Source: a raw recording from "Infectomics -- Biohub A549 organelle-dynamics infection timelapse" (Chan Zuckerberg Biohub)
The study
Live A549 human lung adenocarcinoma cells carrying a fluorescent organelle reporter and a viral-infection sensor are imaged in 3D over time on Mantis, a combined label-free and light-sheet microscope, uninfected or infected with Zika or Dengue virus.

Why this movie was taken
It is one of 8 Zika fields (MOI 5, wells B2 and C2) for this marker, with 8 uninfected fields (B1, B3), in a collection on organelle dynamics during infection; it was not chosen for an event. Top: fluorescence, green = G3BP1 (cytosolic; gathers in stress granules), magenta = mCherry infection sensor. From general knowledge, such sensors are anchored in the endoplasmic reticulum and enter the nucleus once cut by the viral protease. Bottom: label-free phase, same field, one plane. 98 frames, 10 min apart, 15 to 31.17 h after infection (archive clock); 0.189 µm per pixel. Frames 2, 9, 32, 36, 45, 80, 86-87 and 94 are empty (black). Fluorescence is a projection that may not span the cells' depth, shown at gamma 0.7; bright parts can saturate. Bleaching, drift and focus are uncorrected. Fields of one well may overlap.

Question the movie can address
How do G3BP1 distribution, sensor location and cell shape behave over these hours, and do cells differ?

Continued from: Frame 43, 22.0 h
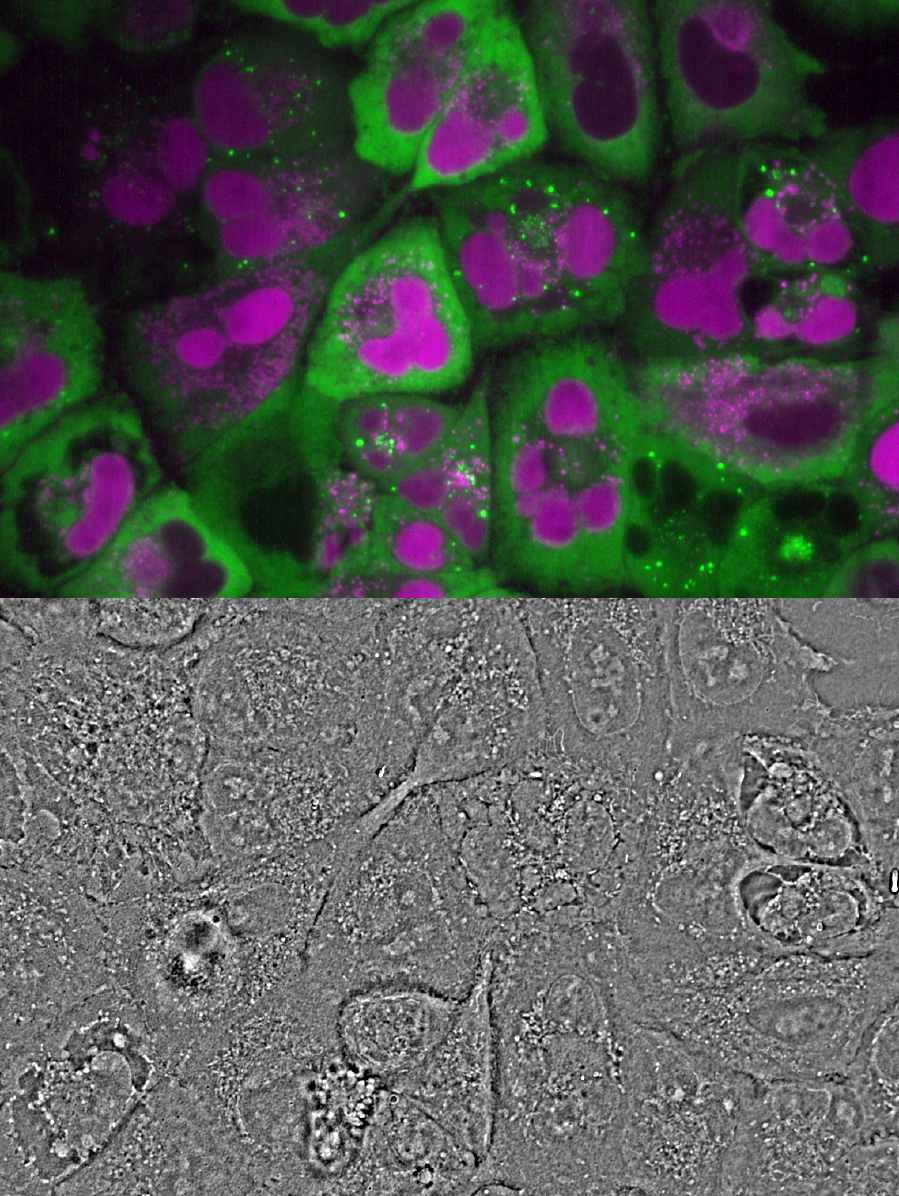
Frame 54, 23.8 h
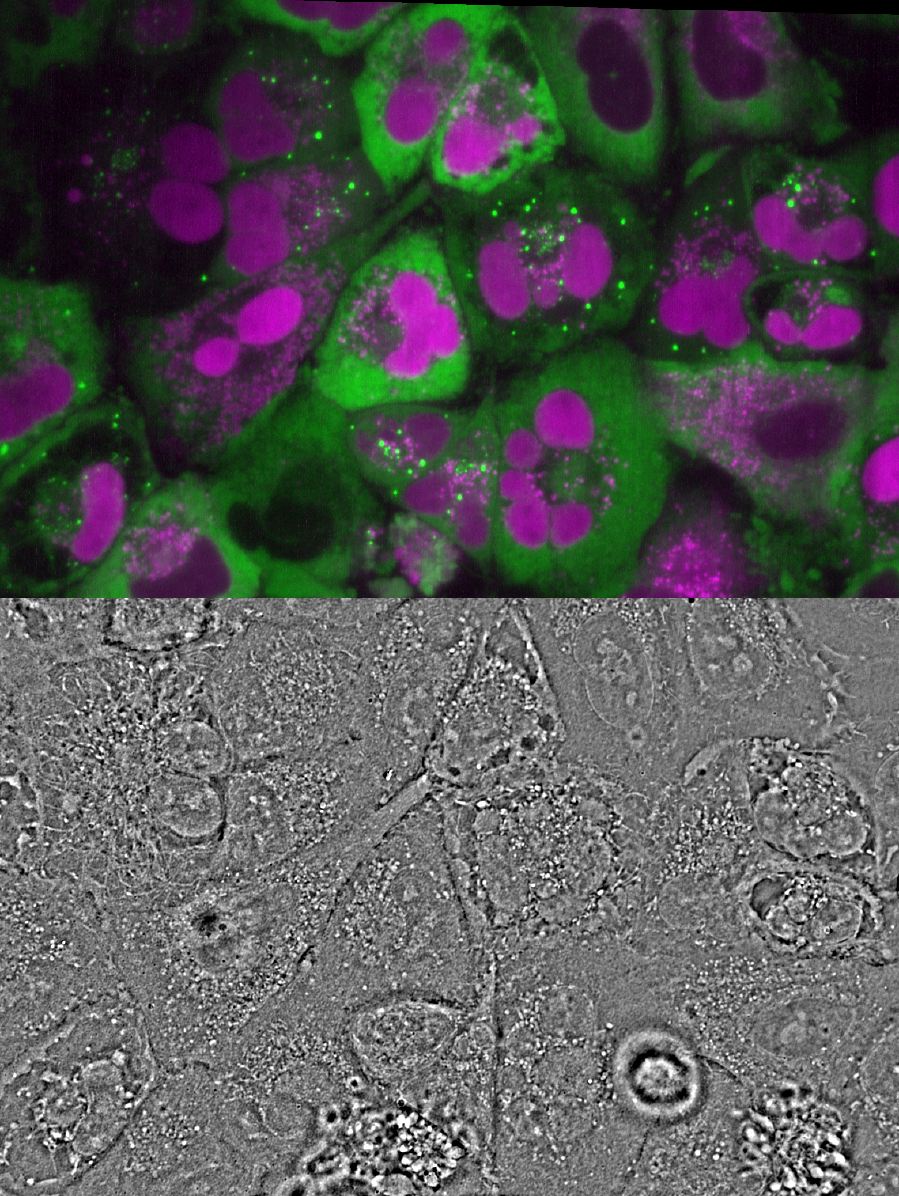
Both stressed, sensor-negative cells die, one after the other. The one with scattered G3BP1 foci is still spread at 22.2 h, but by 22.5 h it has contracted into a blebbing mass and later compacts to a refractile sphere. Its neighbour keeps one large G3BP1 aggregate through 23.2 h, then blebs by 23.3 h. This resembles apoptosis, possibly with secondary lysis; their infection status remains unknown. A sensor-positive cell with many mCherry puncta occupies part of the vacated space. In the small-cell cluster, a second sensor-positive cell distorts by 23.0 h and joins the blebbed debris.

In the upper-left daughters the sensor has now moved mostly into the nuclei: the lower nucleus exceeds its perinuclear signal from 22.2 h, probably because protease activity has built up since they divided.

Vacuolation begins in one bright G3BP1 cell of the upper pair, with a first space by 23.0–23.2 h and several marginal spaces by 23.8 h. The left-edge cell's vacuoles lose definition from 23.0 h and many G3BP1 foci appear by 23.5 h, partly repeating the central cell's sequence, although G3BP1-poor areas remain. Vacuole loss and stress-granule assembly may therefore be linked, perhaps through osmotic stress. The central cell survives with its foci, so condensation does not mean prompt death.

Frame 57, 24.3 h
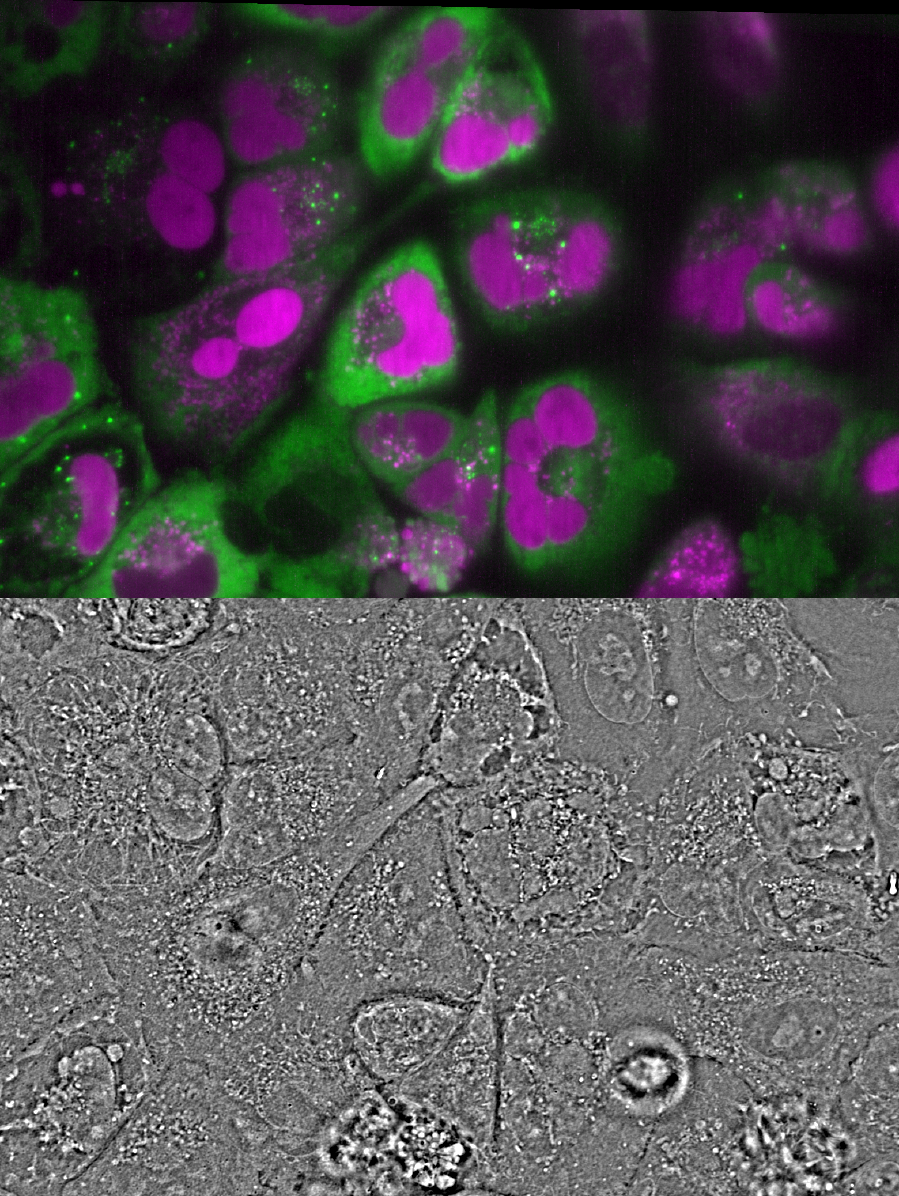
A second vacuolated cell recovers: the lower of the two sharply outlined cells on the right keeps large G3BP1-free spaces through 24.0 h, but by 24.2 h they are gone, G3BP1 fills its cytoplasm, and its phase outline softens. Collapse within about 10 minutes suggests vacuole emptying or rapid fluid loss; the retained nuclear sensor argues against nuclear rupture. No clear burst of foci follows yet, and its upper neighbour has foci while still vacuolated, so vacuole loss may not be needed for condensation. The bright upper-pair cell is still vacuolating, its marginal spaces merging by 24.2 h.

The apparent loss of thin cytoplasm and foci on the right at 24.3 h is a shift in focal depth, since phase shows those cells still spread. The shifted plane shows G3BP1 in the sphere and blebbed debris, so the remains lie above the layer and are not fully lysed.

Several nuclei curve around a rounded, G3BP1-poor zone, perhaps the ER-derived replication compartment that Zika builds beside the nucleus (PMC13517270). The shape is not proof, because uninfected cells also have bean-shaped nuclei beside a perinuclear zone rich in uncut sensor.

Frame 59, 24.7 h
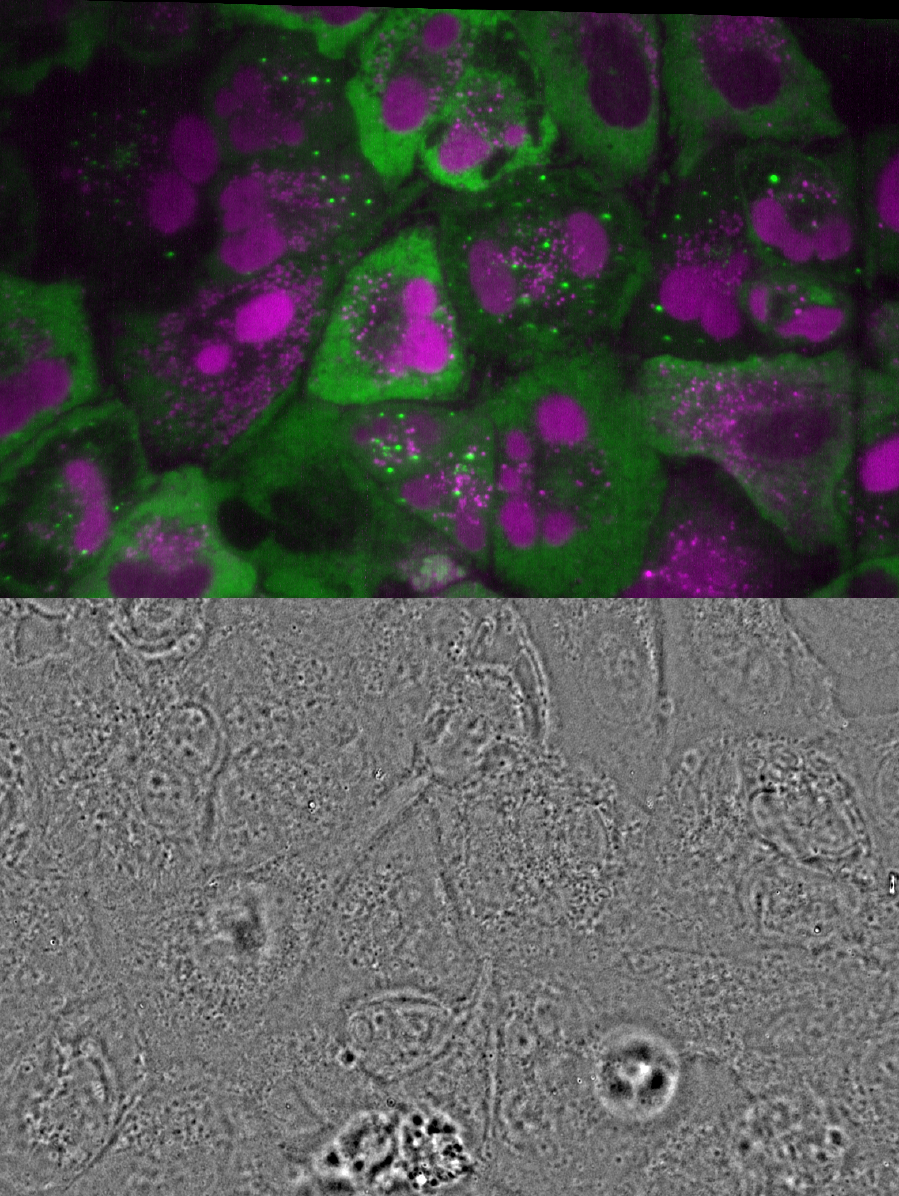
The layer is largely steady, except that vacuolation advances in the bright G3BP1 cell of the upper pair. By 24.5 h its marginal spaces form a large crescent, and at 24.7 h G3BP1-free spaces nearly encircle the nucleus. Its nuclei keep the sensor, so this repeats the stage from which the central cell recovered; whether it will too is open.

Most other differences reflect a lower focal plane. Nuclei look smaller and dimmer because less of each is sampled, not because sensor leaves. Thin cytoplasm and foci return on the right, so those cells stayed spread and stressed. In the central cell, fine G3BP1 dots between the nuclei drop out while scattered peripheral foci remain, suggesting condensates at different heights. The recovered lower-right vacuolated cell shows no burst of foci, weakening my proposed link between vacuole loss and granule assembly.

G3BP1-containing debris disappears from this plane, supporting its position above the layer. The large multilobed nucleus appears as separate bodies near its base, so it may be deeply lobed or truly multiple.

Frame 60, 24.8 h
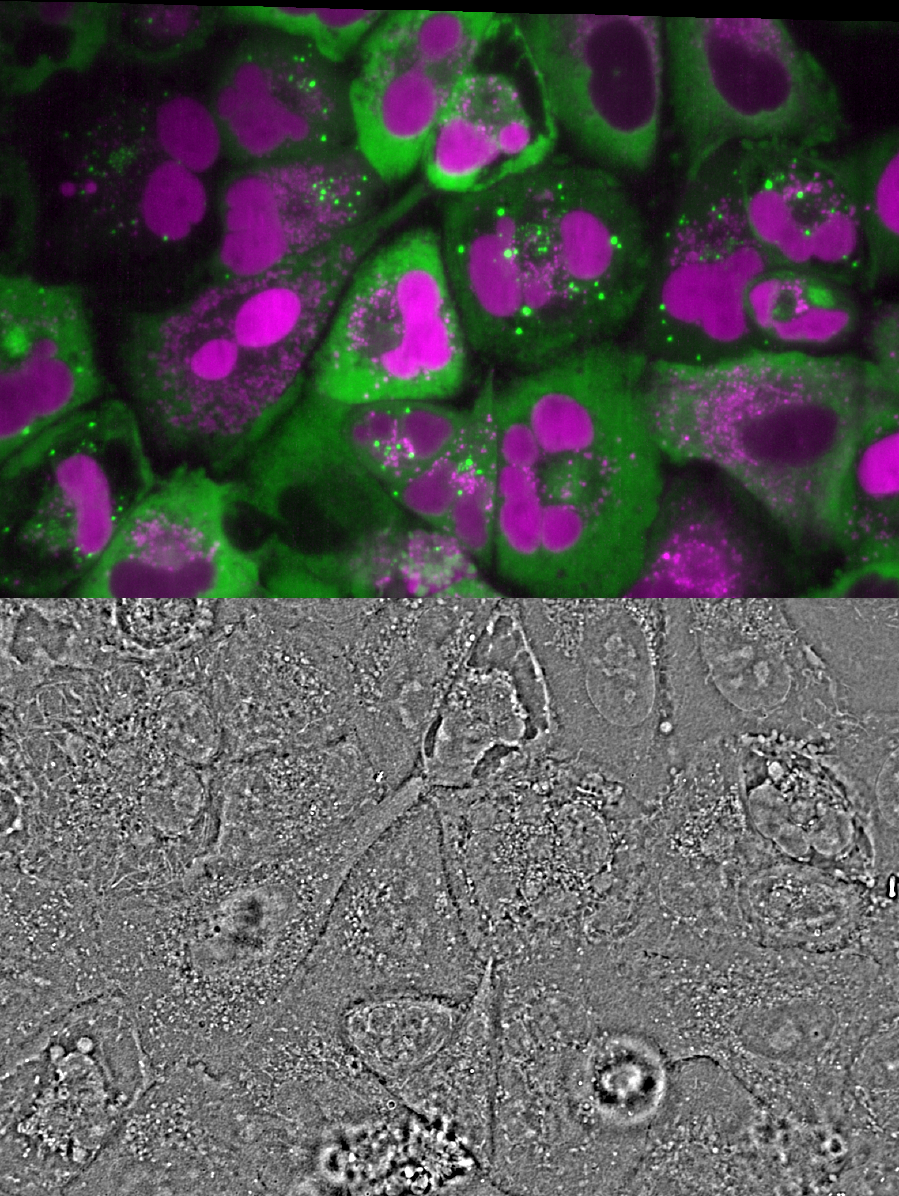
Vacuolation advances in the bright G3BP1 cell of the upper pair, while the rest of the layer holds steady. Its separate marginal spaces have largely merged into one broad compartment. A thin G3BP1-containing rim remains outside it, and phase shows a sharp, scalloped inner border with the organelles crowded against the nucleus. This is probably fusion of swelling vacuoles, as in the central cell before it recovered. Bright nuclear sensor and the surviving rim argue against rupture, and its partner is not vacuolated.

The focal plane has moved back up, so larger, brighter nuclei do not mean more sensor cleavage. In the central cell, the fine G3BP1 dots between the nuclei return and large peripheral foci persist, supporting condensates at different heights and continuing stress without death. The neighbouring triangular cell's nucleus now forms a continuous curve around its G3BP1-poor zone, so it is deeply lobed. The multinucleate cell's bodies touch here, but their borders remain visible, so they may still be separate nuclei.

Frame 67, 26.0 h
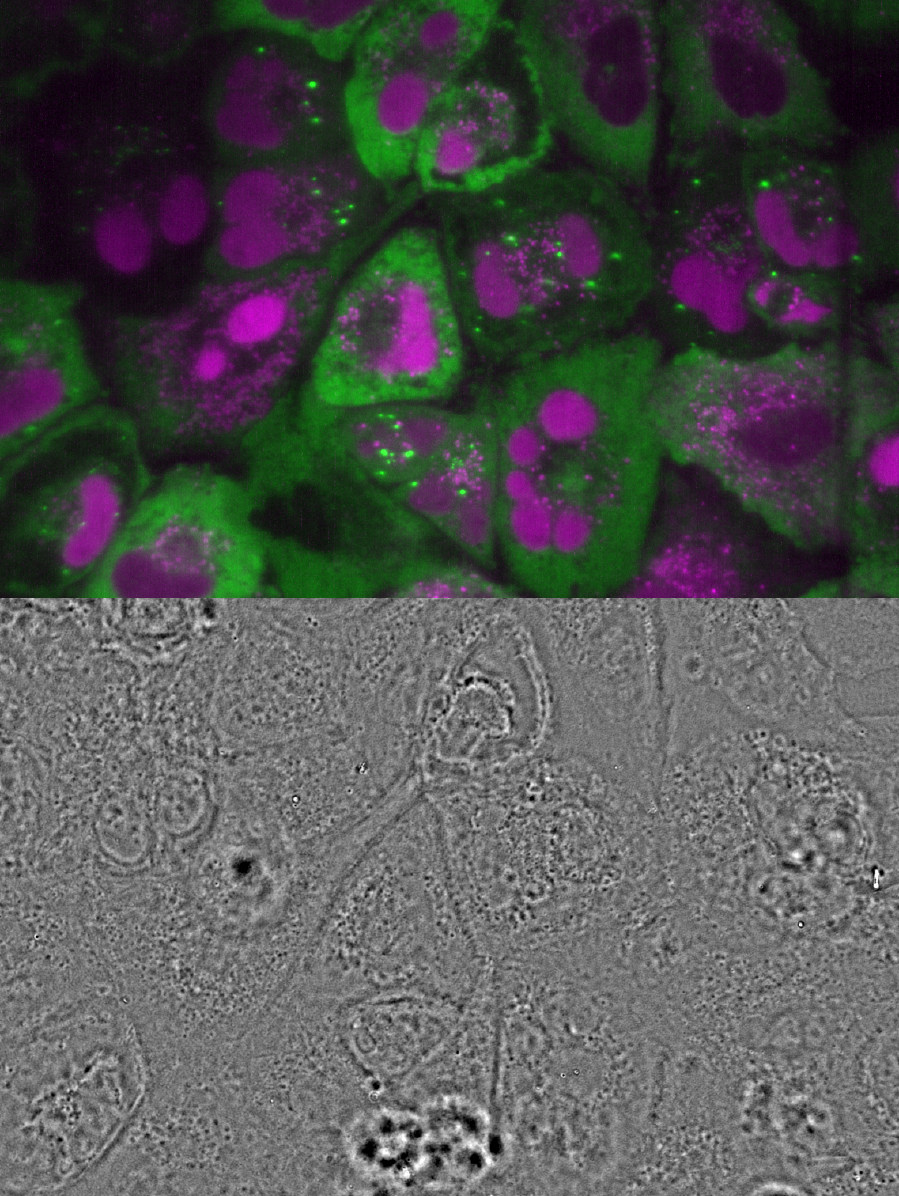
The vacuolated cell of the upper pair neither recovers nor dies. Its main space still holds a broad G3BP1-free cavity about 3 h after the first vacuoles, longer than in the central cell (about 2 h). Nuclear sensor and the G3BP1 rim persist, so its nuclear envelope and plasma membrane are probably intact.

Of the two sharply outlined cells on the right, the lower one, which had lost its vacuoles, may be starting to fail. Its sensor-filled nucleus looks smaller and uneven by 26.0 h, and refractile granules gather over the boundary between the two cells from 25.8 h. Early contraction or blebbing would fit, although a lower focal plane also makes nuclei look smaller. The upper cell loses its crisp phase margin at 25.7 h, but phase contrast drops across the whole field in that frame, and its nucleus and G3BP1 foci persist, so this does not show damage.

In the upper-left two-nucleus cell, the paired nuclei swing from stacked to side by side, mostly between 25.3 and 25.7 h, probably moved by microtubule motors or actomyosin. The refractile dead sphere shrinks to a faint remnant by 25.2 h and is gone by 25.7 h, probably detached. Foci persist in the central cell without death.

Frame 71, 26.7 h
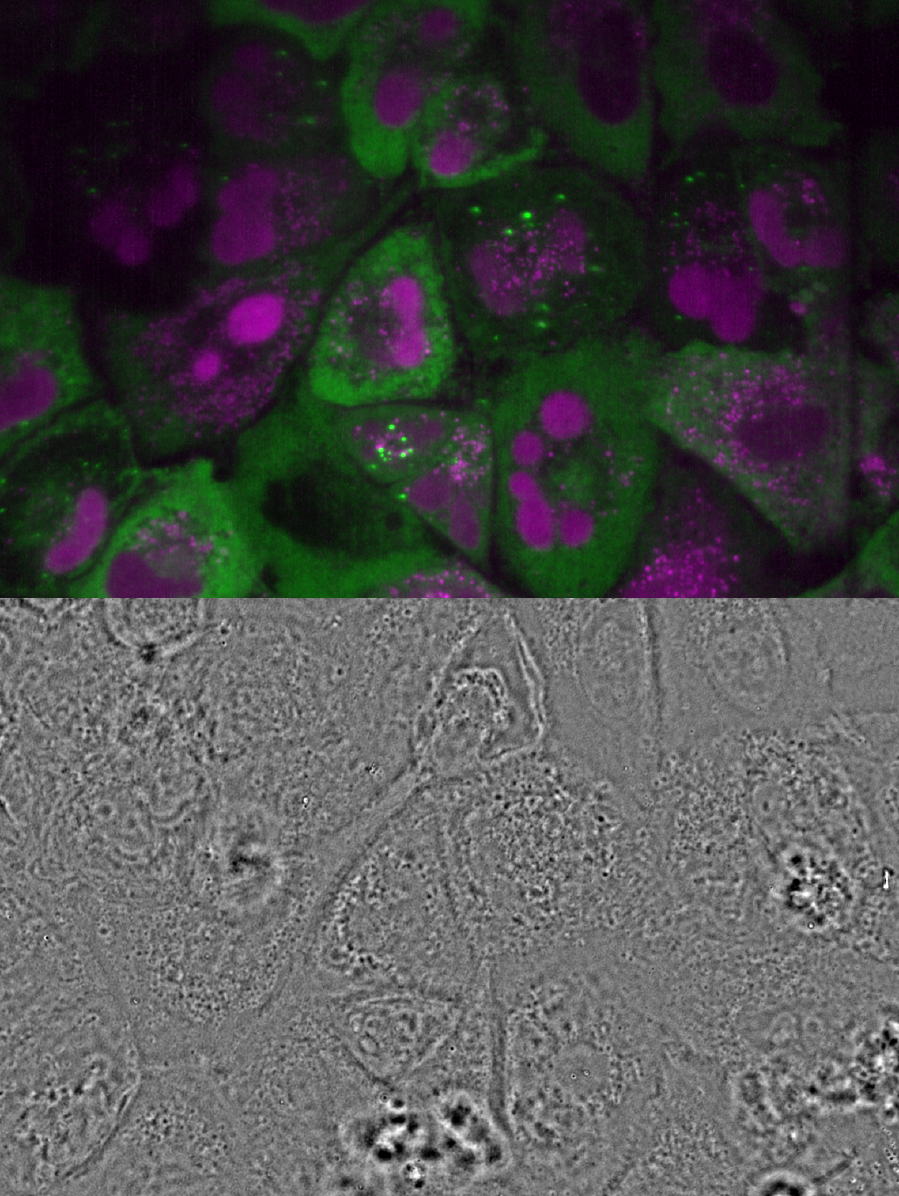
Two sensor-positive cells die at different speeds while most stressed neighbours survive. The lower of the two sharply outlined cells on the right breaks down first: its compact nuclear sensor becomes a blurred, patchy ring by 26.2 h and has left this plane by 26.3 h. A tight refractile clump remains at 26.5–26.7 h, consistent with apoptotic fragmentation and lifting above the layer. Its vacuoles had disappeared 2 h earlier, so vacuole loss did not guarantee survival. The upper cell instead keeps an intact, curved sensor-filled nucleus and G3BP1 foci, so only one of the pair is dying.

The right-edge cell collapses faster, keeping a bright nucleus through 26.5 h but showing fragmented sensor and clustered blebs at 26.7 h.

In the upper-left two-nucleus cell, the smooth nuclear outlines become lobed and overlapping at 26.7 h, which defocus may explain. The upper-pair cell's vacuole persists in phase; its missing G3BP1 side rim probably reflects a shifted plane. The central cell's foci rearrange without clearing.

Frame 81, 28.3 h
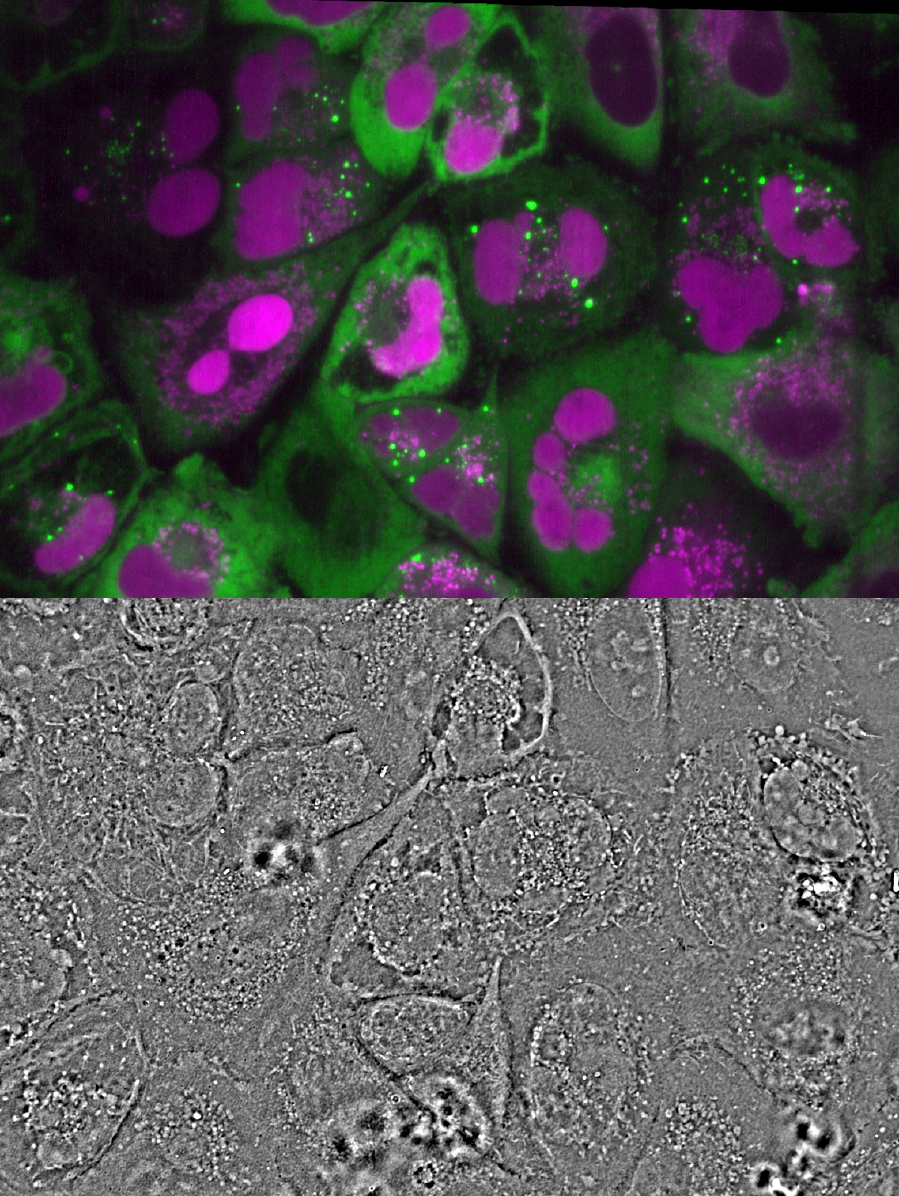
Vacuolation now reaches the triangular cell with the G3BP1-poor zone. A small G3BP1-free space appears at one corner by 27.0 h, grows over the next hour, and by 28.3 h is a large cavity with further spaces beside the nucleus. The gradual start fits swelling and perhaps fusion of ER- or endosome-derived vacuoles, though the sharper final view exaggerates the last step. Its nucleus keeps the sensor and no clear foci have formed, so vacuolation can again precede or occur without visible G3BP1 condensation. A sensor-positive cell at the left edge, which already holds a bright G3BP1 body beside its nucleus, also opens G3BP1-poor spaces by 28.3 h.

The upper-pair cell remains vacuolated after more than 5 h. Its G3BP1 rim is complete in this plane, so its plasma membrane is probably intact. Foci persist but rearrange in the central cell and small-cell cluster, indicating sustained stress without prompt death.

In the upper-left two-nucleus cell, the nuclei return to a stacked arrangement with smooth outlines, so their earlier lobing was mainly defocus. The sudden nuclear brightening across the layer at 28.3 h likewise reflects imaging, not a burst of cleavage.

